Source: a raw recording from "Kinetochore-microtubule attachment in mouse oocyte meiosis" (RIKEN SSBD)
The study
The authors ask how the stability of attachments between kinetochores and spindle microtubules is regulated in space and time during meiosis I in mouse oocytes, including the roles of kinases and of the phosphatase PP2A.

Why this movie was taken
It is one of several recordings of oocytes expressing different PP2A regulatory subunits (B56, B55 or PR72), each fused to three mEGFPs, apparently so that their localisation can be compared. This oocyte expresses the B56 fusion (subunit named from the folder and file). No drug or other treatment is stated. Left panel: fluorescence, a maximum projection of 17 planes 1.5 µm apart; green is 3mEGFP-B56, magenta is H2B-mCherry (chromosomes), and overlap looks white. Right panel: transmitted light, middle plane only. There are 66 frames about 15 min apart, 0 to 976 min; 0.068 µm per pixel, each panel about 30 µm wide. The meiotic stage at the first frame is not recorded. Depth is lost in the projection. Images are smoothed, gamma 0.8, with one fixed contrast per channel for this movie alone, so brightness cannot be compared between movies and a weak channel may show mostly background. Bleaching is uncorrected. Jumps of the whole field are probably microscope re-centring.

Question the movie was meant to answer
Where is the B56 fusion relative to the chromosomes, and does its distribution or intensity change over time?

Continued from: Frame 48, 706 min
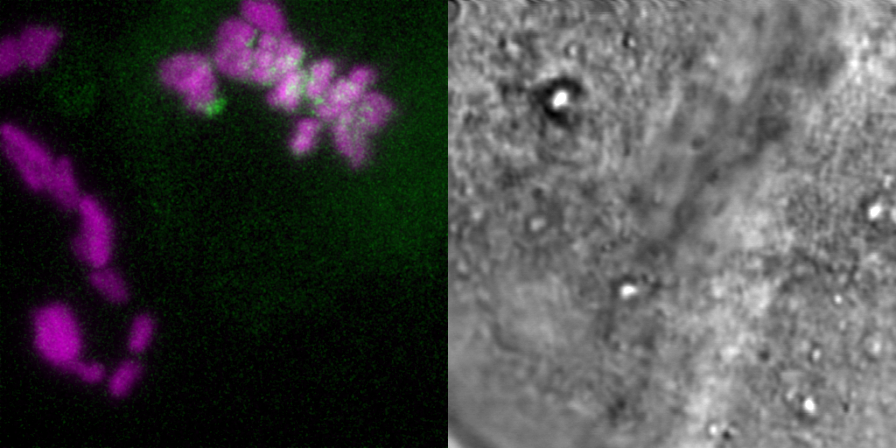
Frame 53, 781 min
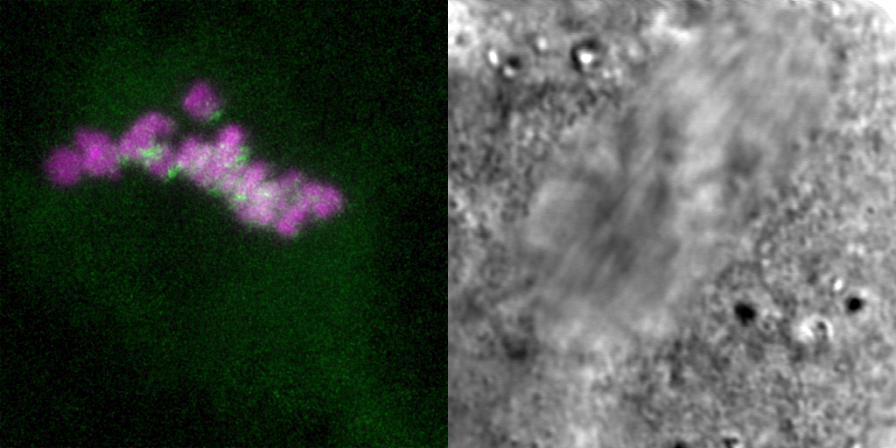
The oocyte is nearing metaphase II alignment, with its second spindle drawing most remaining chromosomes to the equator. The off-axis group becomes continuous with the end of the band by about 766 min, through congression or overlap in projection, and its outermost bodies still trail outward at 781 min. The small straggler on one side is no longer separate by 781 min. Together band and trailing group are now about 20 µm long and 4–5 µm deep. One body lies a few micrometres off the band's opposite side from 766 min, perhaps a chromosome previously at the edge of view. Fine streaks fill an organelle-poor zone crossing the band, strengthening the case for spindle fibres over a cell interface.

B56 keeps building up: foci persist along the band's middle, and the weaker coat over the chromosome bodies is brighter than at 706 min. A bright focus stays on the off-axis group as it meets the band, so recruitment is not simply lost there, but the trailing outermost bodies carry almost none. The off-band body carries a faint focus facing the plate.

Sister chromatids have not visibly separated. Arrest at metaphase II would be expected, but it cannot yet be distinguished from late congression. Most polar-body chromosomes have left the field.

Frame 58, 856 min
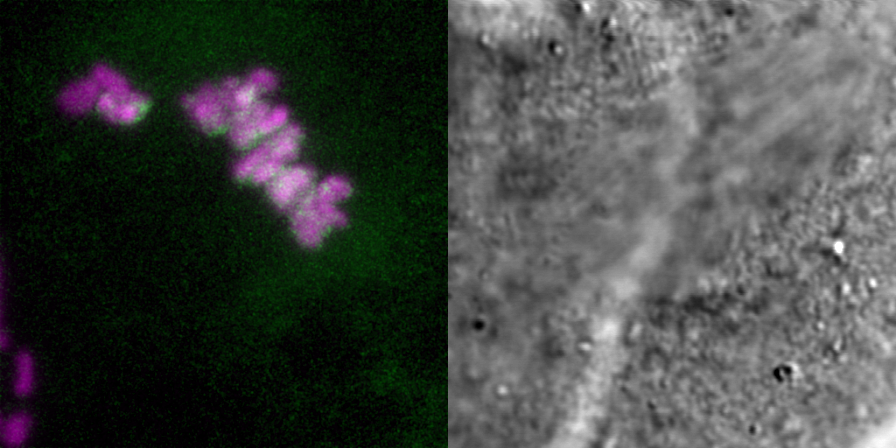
The second meiotic spindle is holding most chromosomes at its equator, but one group remains unaligned, so the oocyte is probably still in late prometaphase II. The main plate is now about 15 by 5 µm. The off-band body joins its edge by 796 min, probably through congression. At the same time a group of about three bodies is distinct from the plate, about 2-3 µm away, and stays so through 856 min.

B56 on the plate, as foci and as a coat over the chromosomes, stays bright until 826 min, then dips modestly at 841–856 min. The cytoplasmic haze and H2B dip at 841 min too, so a change of depth probably explains much of it, and the dip cannot be read as loss on attachment. Within the outlying group, the plate-facing body keeps a focus at its tip while the outer bodies carry little.

Polar-body chromosomes re-enter view, still condensed and without foci, beyond a pale strip that is probably the cell interface. Its path toward the spindle leaves the outlying group's side uncertain. No sister separation is visible.

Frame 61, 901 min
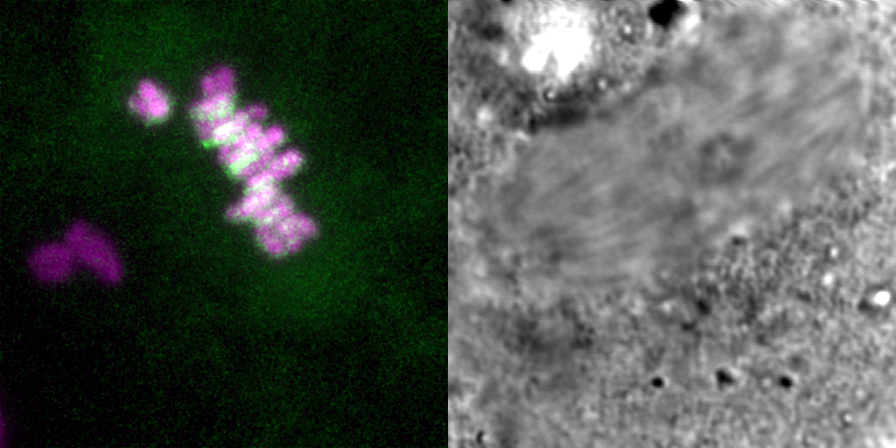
The second meiotic spindle is now clearly bipolar, with nearly all oocyte chromosomes on its equator, so metaphase II is close. From 871 min an organelle-poor zone about 10 µm wide contains fine streaks, probably spindle fibres, running across the plate. The rod-like chromosomes lie side by side, roughly parallel to the streaks.

The outlying group separates by 871 min into two small bodies and a dim, bent piece without B56. By 886 min one small body is no longer distinct and has probably joined the plate; the other lies 1–2 µm off at 901 min. The bent piece stays apart, near the presumed spindle pole. Resembling polar-body chromatin, it probably overlapped the group in projection, so I overcounted unaligned chromosomes at 856 min.

B56 brightens again, both as foci and short bars along mid-plate and over the chromosome bodies, ending above its level before the dip. H2B also brightens, so depth contributes, but bleaching cannot explain it. The outlier carries a diffuse coat nearly as bright as the plate's with few sharp foci, so alignment does not clearly set B56 levels. The bent piece has almost none despite clear H2B, which argues that the coat is B56 rather than spill-over from H2B. No sister separation is visible.

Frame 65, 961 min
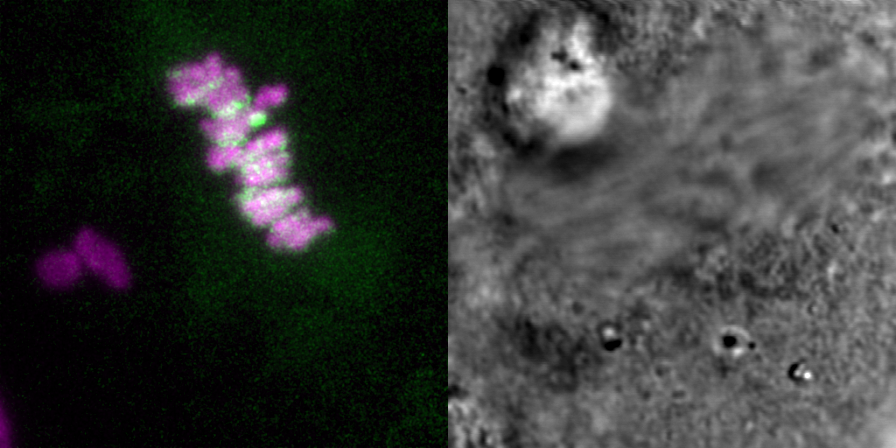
The oocyte has brought its last clear outlier to the second spindle's equator, so it is probably reaching metaphase II. At 916 min the outlier has barely moved, but chromatin now bridges it to the loosened end of the plate. By 931 min it abuts the plate, and from 946 min it can no longer be told apart, as expected of late congression. The plate is about 16 by 4 µm, and spindle-like streaks still cross it.

Alignment is not perfectly static: a small body stands off the plate's opposite side at 961 min, probably the chromosome already protruding there at 916–946 min. The brightest B56 focus lies between it and the plate, but a bright focus sat at about the same place from 916 min, before the body stood clear. PP2A-B56 is therefore probably concentrated at a kinetochore or pericentromere there without needing displacement.

B56 also persists along mid-plate and over the chromosomes, unlike its fading before anaphase I. With no sister separation, this fits cohesed centromeres and the expected metaphase II arrest, though the arrest itself is unproven. The presumed polar-body chromatin remains B56-free.

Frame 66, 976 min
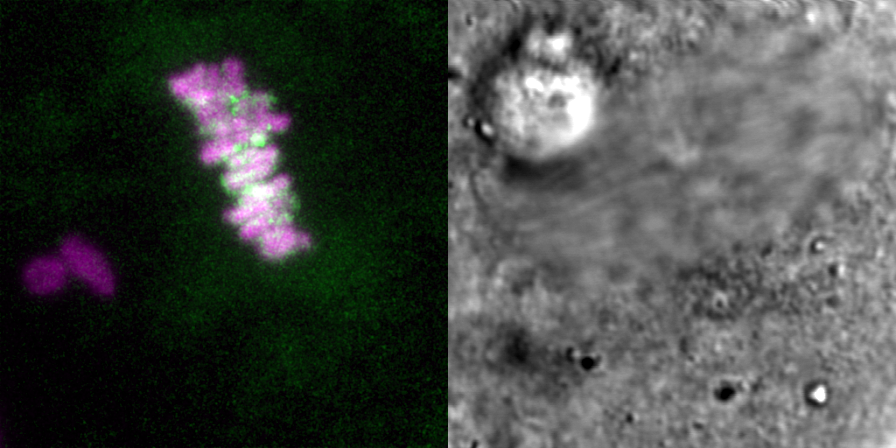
The second meiotic spindle is holding the oocyte's chromosomes in a plate about 16 by 4-5 µm, with spindle-like streaks still crossing it, so the oocyte is probably at metaphase II. The small body off the plate at 961 min now touches or overlaps it, leaving only protruding chromosome tips. Its excursion was brief, perhaps an oscillation about the equator, although rotation or overlap could close the gap in projection.

A bright B56 focus persists within the plate beside that region but no longer stands out from the others, so it does not depend on displacement. Other specks and bars persist along mid-plate, some toward its edges, fitting kinetochores or pericentromeres seen at slightly different angles, over a weaker coat that covers the chromosomes' whole depth.

The recording ends without sister separation, consistent with metaphase II arrest but not proof of it. Across the movie, B56 foci appear in prometaphase I and are joined by a chromosome-wide coat; both fade at anaphase I, give way to signal at the presumed midzone, then return more strongly in meiosis II. The polar-body chromatin still in view lacks B56, although fainter foci were present on that set earlier.

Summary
In mouse oocytes, spindle microtubules capture kinetochores. Aurora kinases destabilise incorrect attachments, while PP2A-B56 is known from other work to help stabilise them. This oocyte began in prophase arrest, with its nucleus intact and most B56 outside it. The nucleus broke down by 15 min, and bivalents individualised by 90–120 min. They then rearranged for hours, probably moved by an assembling spindle, and were roughly parallel by 360 min. Homologues separated between 390 and 405 min. The chromosomes stayed condensed into meiosis II: the oocyte's set scattered at 496 min, gathered into a band by 706 min, and formed a plate by 976 min on a probable bipolar spindle, whose fibres appear as streaks in transmitted light. Stragglers joined late, and sisters did not visibly separate, consistent with metaphase II arrest. A second condensed set, probably in the polar body, stayed behind, although extrusion itself was not clearly seen.

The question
The movie answers this largely. B56 is mainly cytoplasmic at 0 min. Foci appear tentatively at 150–165 min and clearly by 195–240 min, at bivalent tips, brighten until about 300 min and then hold. A weaker coat over whole bivalents builds up to 360 min. Both dim from 390 min; weak foci remain at 405 min and none are convincing at 420 min. B56 then concentrates off the chromosomes at a presumed midzone or midbody (435–526 min, brightest at 496 min, gone by about 571 min). Foci return at 511–526 min, and foci plus a coat over the chromosomes strengthen until 901 min and persist to 976 min. Distribution and chromosomal intensity therefore clearly change. Kinetochore versus pericentromere is unresolved without a marker, and intensity trends are confounded by depth, bleaching and possible changes in fusion expression. A second B56 oocyte in the set shows the same loss, off-chromosome body and return.

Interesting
1. B56 forms an H2B-free, cup-shaped body about 5 µm long after anaphase I. Mouse oocyte midbodies carry a cap facing the polar body (PMC10602078), and B56 could act there on midzone microtubules or abscission. I am confident of the accumulation, moderately of its identity. Imaging tubulin, PRC1 and MKLP1, then acutely inhibiting B56 binding at anaphase, would test this.

2. Polar-body chromosomes briefly regain faint foci (about 541–690 min) and then lose them, while the oocyte's strengthen. The polar body may lose B56, its recruiters or M-phase kinase activity. Confidence in the faint foci is moderate, and in the cause low, because much of that set is often out of view. Staining both sets for B56, BubR1, Sgo2 and Cdk1 substrates over time would separate these options.

3. Both chromosomal pools fall at anaphase I yet remain on the metaphase II plate. Sgo2 is displaced at meiosis I exit and recruited again in meiosis II (PMC12436617), which could set the foci, and Cdk1-dependent RepoMan, known to bring PP2A-B56 to chromosomes in other cells (PMC4703885), could set the coat. BubR1 may contribute to the foci. Confidence in these explanations is low. B56 mutants unable to bind Sgo2, or the shared motif of BubR1 and RepoMan, imaged with a centromere marker in several oocytes, would test them.

